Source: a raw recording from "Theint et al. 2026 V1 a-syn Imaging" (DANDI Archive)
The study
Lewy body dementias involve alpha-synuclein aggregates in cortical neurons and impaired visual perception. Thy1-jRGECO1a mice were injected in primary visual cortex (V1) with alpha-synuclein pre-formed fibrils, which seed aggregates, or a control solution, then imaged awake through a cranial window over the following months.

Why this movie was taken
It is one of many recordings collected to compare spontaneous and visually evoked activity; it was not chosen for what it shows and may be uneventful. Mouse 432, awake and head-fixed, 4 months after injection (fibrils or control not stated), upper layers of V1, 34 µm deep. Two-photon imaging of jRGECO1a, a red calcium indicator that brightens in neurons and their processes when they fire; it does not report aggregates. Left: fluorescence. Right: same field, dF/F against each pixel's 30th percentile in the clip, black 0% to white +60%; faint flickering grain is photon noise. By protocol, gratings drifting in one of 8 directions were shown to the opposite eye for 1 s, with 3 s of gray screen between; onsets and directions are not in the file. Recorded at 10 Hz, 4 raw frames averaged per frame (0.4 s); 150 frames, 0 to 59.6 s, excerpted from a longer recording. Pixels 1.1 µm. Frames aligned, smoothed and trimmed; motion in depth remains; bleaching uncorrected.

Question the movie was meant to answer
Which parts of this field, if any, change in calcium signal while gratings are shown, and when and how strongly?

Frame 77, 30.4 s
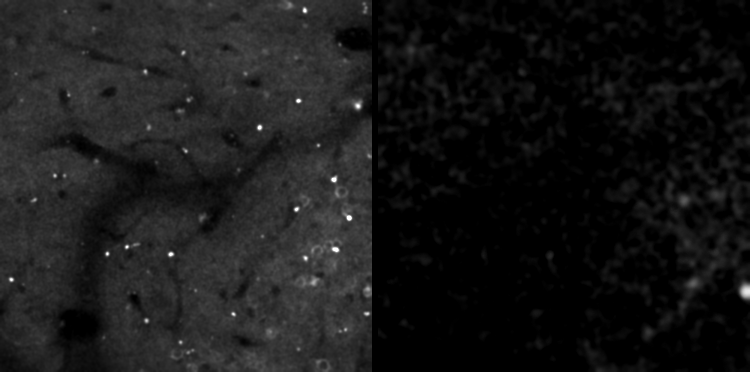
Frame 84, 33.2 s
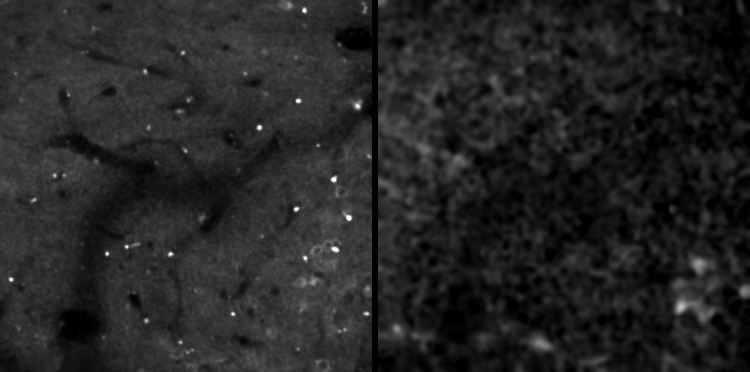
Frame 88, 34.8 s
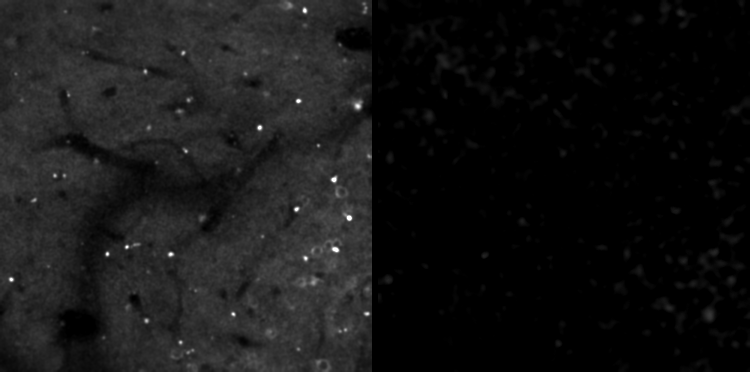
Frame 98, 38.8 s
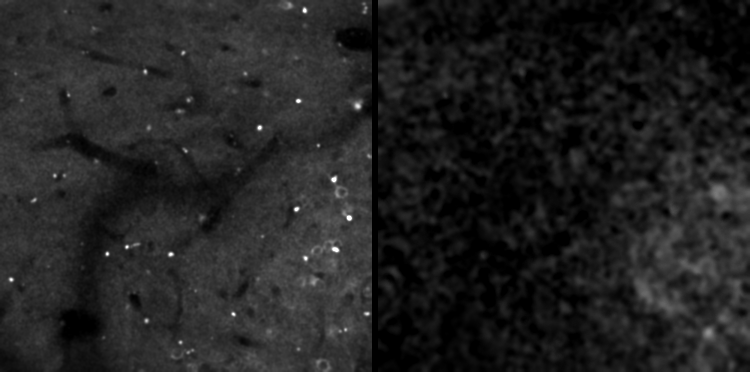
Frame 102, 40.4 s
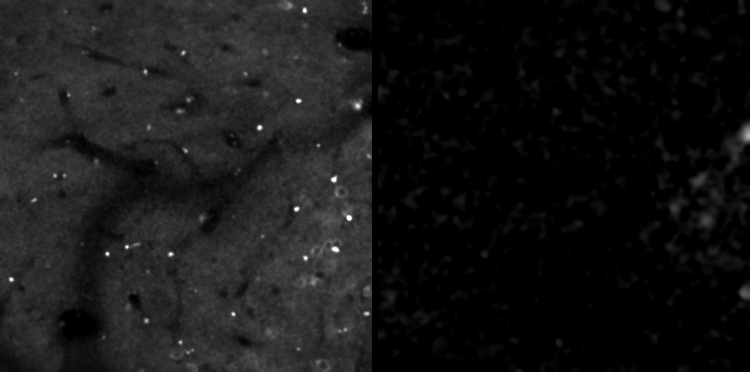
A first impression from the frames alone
The lower margin neuron bursts just after the cluster in three events but not in others. The summary calls this neuron poorly locked to the cycle. Yet its bursts at 25.6, 33.6 and 49.6 s each come about one frame after the cluster is bright at 25.2, 33.2 and 49.2 s. At 37.2 s the cluster fires strongly, with a different cell higher on the right saturating the display, and the lower margin neuron is not active. Most of its bursts in the notes (2.0, 14.0, 22.0, 25.6, 30.4, 33.6, 49.6 s) also fall near 1.6 to 2.4 s of a 4 s cycle counted from the clip start, with exceptions at 3.6, 8.4, about 40 and 59.6 s. It may be a late follower of one version of the cluster's activity, with spontaneous bursts added. The neuron is already partly raised at 25.2 and 33.2 s, so overlapping onset or shared input is also possible.

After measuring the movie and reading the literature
One edge neuron peaks later than its neighbours
In a mouse watching moving stripes, one brain cell at the edge of the image reached its peak after a nearby group of cells in three of the group's six bursts, but it had usually begun to brighten at the same time, so this need not mean that the group drives it.

The two tests that would settle this cannot be run: there are no 10 Hz frames and no grating log. What can be tested narrows the claim.

In upper visual cortex of an awake mouse, a few ring-shaped cells at lower right brighten together, in six detected events in this minute. The first reader thought a margin neuron followed them. The burst times identify it as a soma cut by the right edge, not the ring at the bottom margin.

Seen: in 3 of 6 cluster events (24.8, 32.8, 48.8 s) the edge cell reaches half its rise 0.43, 0.80 and 0.48 s after the cluster, and 4 of 4 cluster cells are earlier each time. The whole soma brightens, so a sliding edge is not the cause. The third event is weak and overlaps slight motion. In 1 of 6, at 14.0 s, the two rise together. In 2 of 6, at 37.2 and 41.6 s, there is no later burst, only a one-frame 12% rise at 37.2 s. Seven of 11 edge bursts have no cluster event.

Against 'just after': the edge cell already begins to brighten in the cluster's own frame in 2 of the 3 lagged events. Cells starting together, one firing 1.2 s and the other 0.3 s, peak 0.4-0.8 s apart once four frames are averaged. Burst length alone can therefore produce the visible delay in peak, though not the whole half-rise lag, which in simulation stays below about 0.3 s. A slower ramp, or a true delay at 32.8 s, remains.

Chance is a serious rival. The 4 of 6 count within 0.2-1.0 s beats time shifts (p<0.01), but a tighter window gives 2 of 6 and p=0.056. Allowing for choice of partner, p=0.047 over all cells and 0.094 for the cluster; about 30 of 2652 pairs do as well. Lagged pairs exceed both nulls in 0 of 4 other grating movies and in the single spontaneous movie. The claimed timing in the 4 s cycle is absent (p=0.65).

Inferred, untested: shared input recruits overlapping subsets, and the edge cell joins one subset slowly. Cell C is strongest in the three lagged events and silent at 37.2 s, but it also fires weakly at 41.6-42.4 s without the edge cell. No connection between cells is needed, and none is shown.

The source paper could not be opened. The nearest paper opened, PMC4537103, reports delayed responses in mouse V1; recurring V1 ensembles are also known (PMC8376248). What is left is the order within one cell-cluster pair in one minute, and it is not established. The raw recording with grating directions would decide.

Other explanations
1. Chance alignment in a pair chosen afterwards (about 28%). FOR: 3 lagged events; selection-aware p=0.047 over all leaders and 0.094 for the cluster; about 30 of 2652 pairs are as good; cluster-average correlation is lost without one event (p=0.11). AGAINST: p<0.01 for the 4 of 6 count and 0 of 14 whole-cycle shifts reach the observed correlation, neither corrected for selection.

2. Directed local sequence, cluster driving the edge cell (about 7%). FOR: half-rise sign is the same in 3 of 3. AGAINST: first rise is not later in 2 of 3; lag varies 0.43-0.80 s and is about zero at 14.0 s; edge amplitude (117, 91, 33%) does not follow cluster amplitude (21, 18, 22%); no follower in 2 of 6; 7 of 11 edge bursts lack the cluster.

3. Artefact (about 5%). Four raw frames are averaged, so onset order below 0.4 s is lost and peak order can be produced by burst length; this can make the 'one frame' lag from the display alone. Smoothing, the field edge cutting the soma and slight motion at frame 125 add doubt to the third event. AGAINST as a full account: 96-100% of the soma's pixels brighten at frames 64-66, 84-86 and 124-125, it is in the fluorescence panel, and half-rise lags exceed the simulated range.

4. Locomotion, arousal or eye movement: no behaviour trace; counted within shared drive.

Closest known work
Nearest opened: PMC4537103, awake mouse V1; a brief grating flash gives an early and an orientation-selective late response hundreds of ms later. Same: delayed V1 activity. Different: both phases are described for V1 neurons after flashes; no late LFP for flashes over 200 ms. Left as new here: only the order within this one pair of cell and cluster, which is not established.

PMC6181368 (opened): Thy1-jRGECO1a V1 cells, 8-direction gratings, 1 Hz modulation, half-decay 110-180 ms; passages read do not measure order between cells.

PMC8376248 (opened): recurring V1 L2/3 ensembles, circular-shift nulls; same kind of subset recruitment, but coactivity within frames.

PMC8643497 (opened): fibril-seeded mice, raised pairwise correlation during whisking in S1; another area, not lagged.

PMC11039481 (opened): V1 latencies of about 40-112 ms to rectangles and illusory gratings; much shorter.

PMC4461687 (could not be opened): recalled as about sequential V1 activity; a lead, not a test.

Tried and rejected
Bottom-margin ring (323,366) as the reader's neuron: times do not match. Cell (167,345): rises with the cluster at about zero lag, also at 37.2 s. Preference for 1.6-2.4 s: not supported. Population 4 s locking in this field: none (p=0.67), although the same measure finds it in rec_16236030 (p<0.0001) and rec_16236317 (p=0.0004) and not in the spontaneous movie (p=0.43). Lag spread among strongly locked cells elsewhere: six of seven within about 0.2 s in rec_16236317, three of four within about 0.3 s in rec_16236030; too few to judge. My earlier statement that every onset led was too strong: threshold onsets coincide in 2 of 3. Two scripts failed part-way and were redone. Cannot be run: 10 Hz deconvolution (raw frames not supplied), direction test (no stimulus log), full-recording phase histogram.

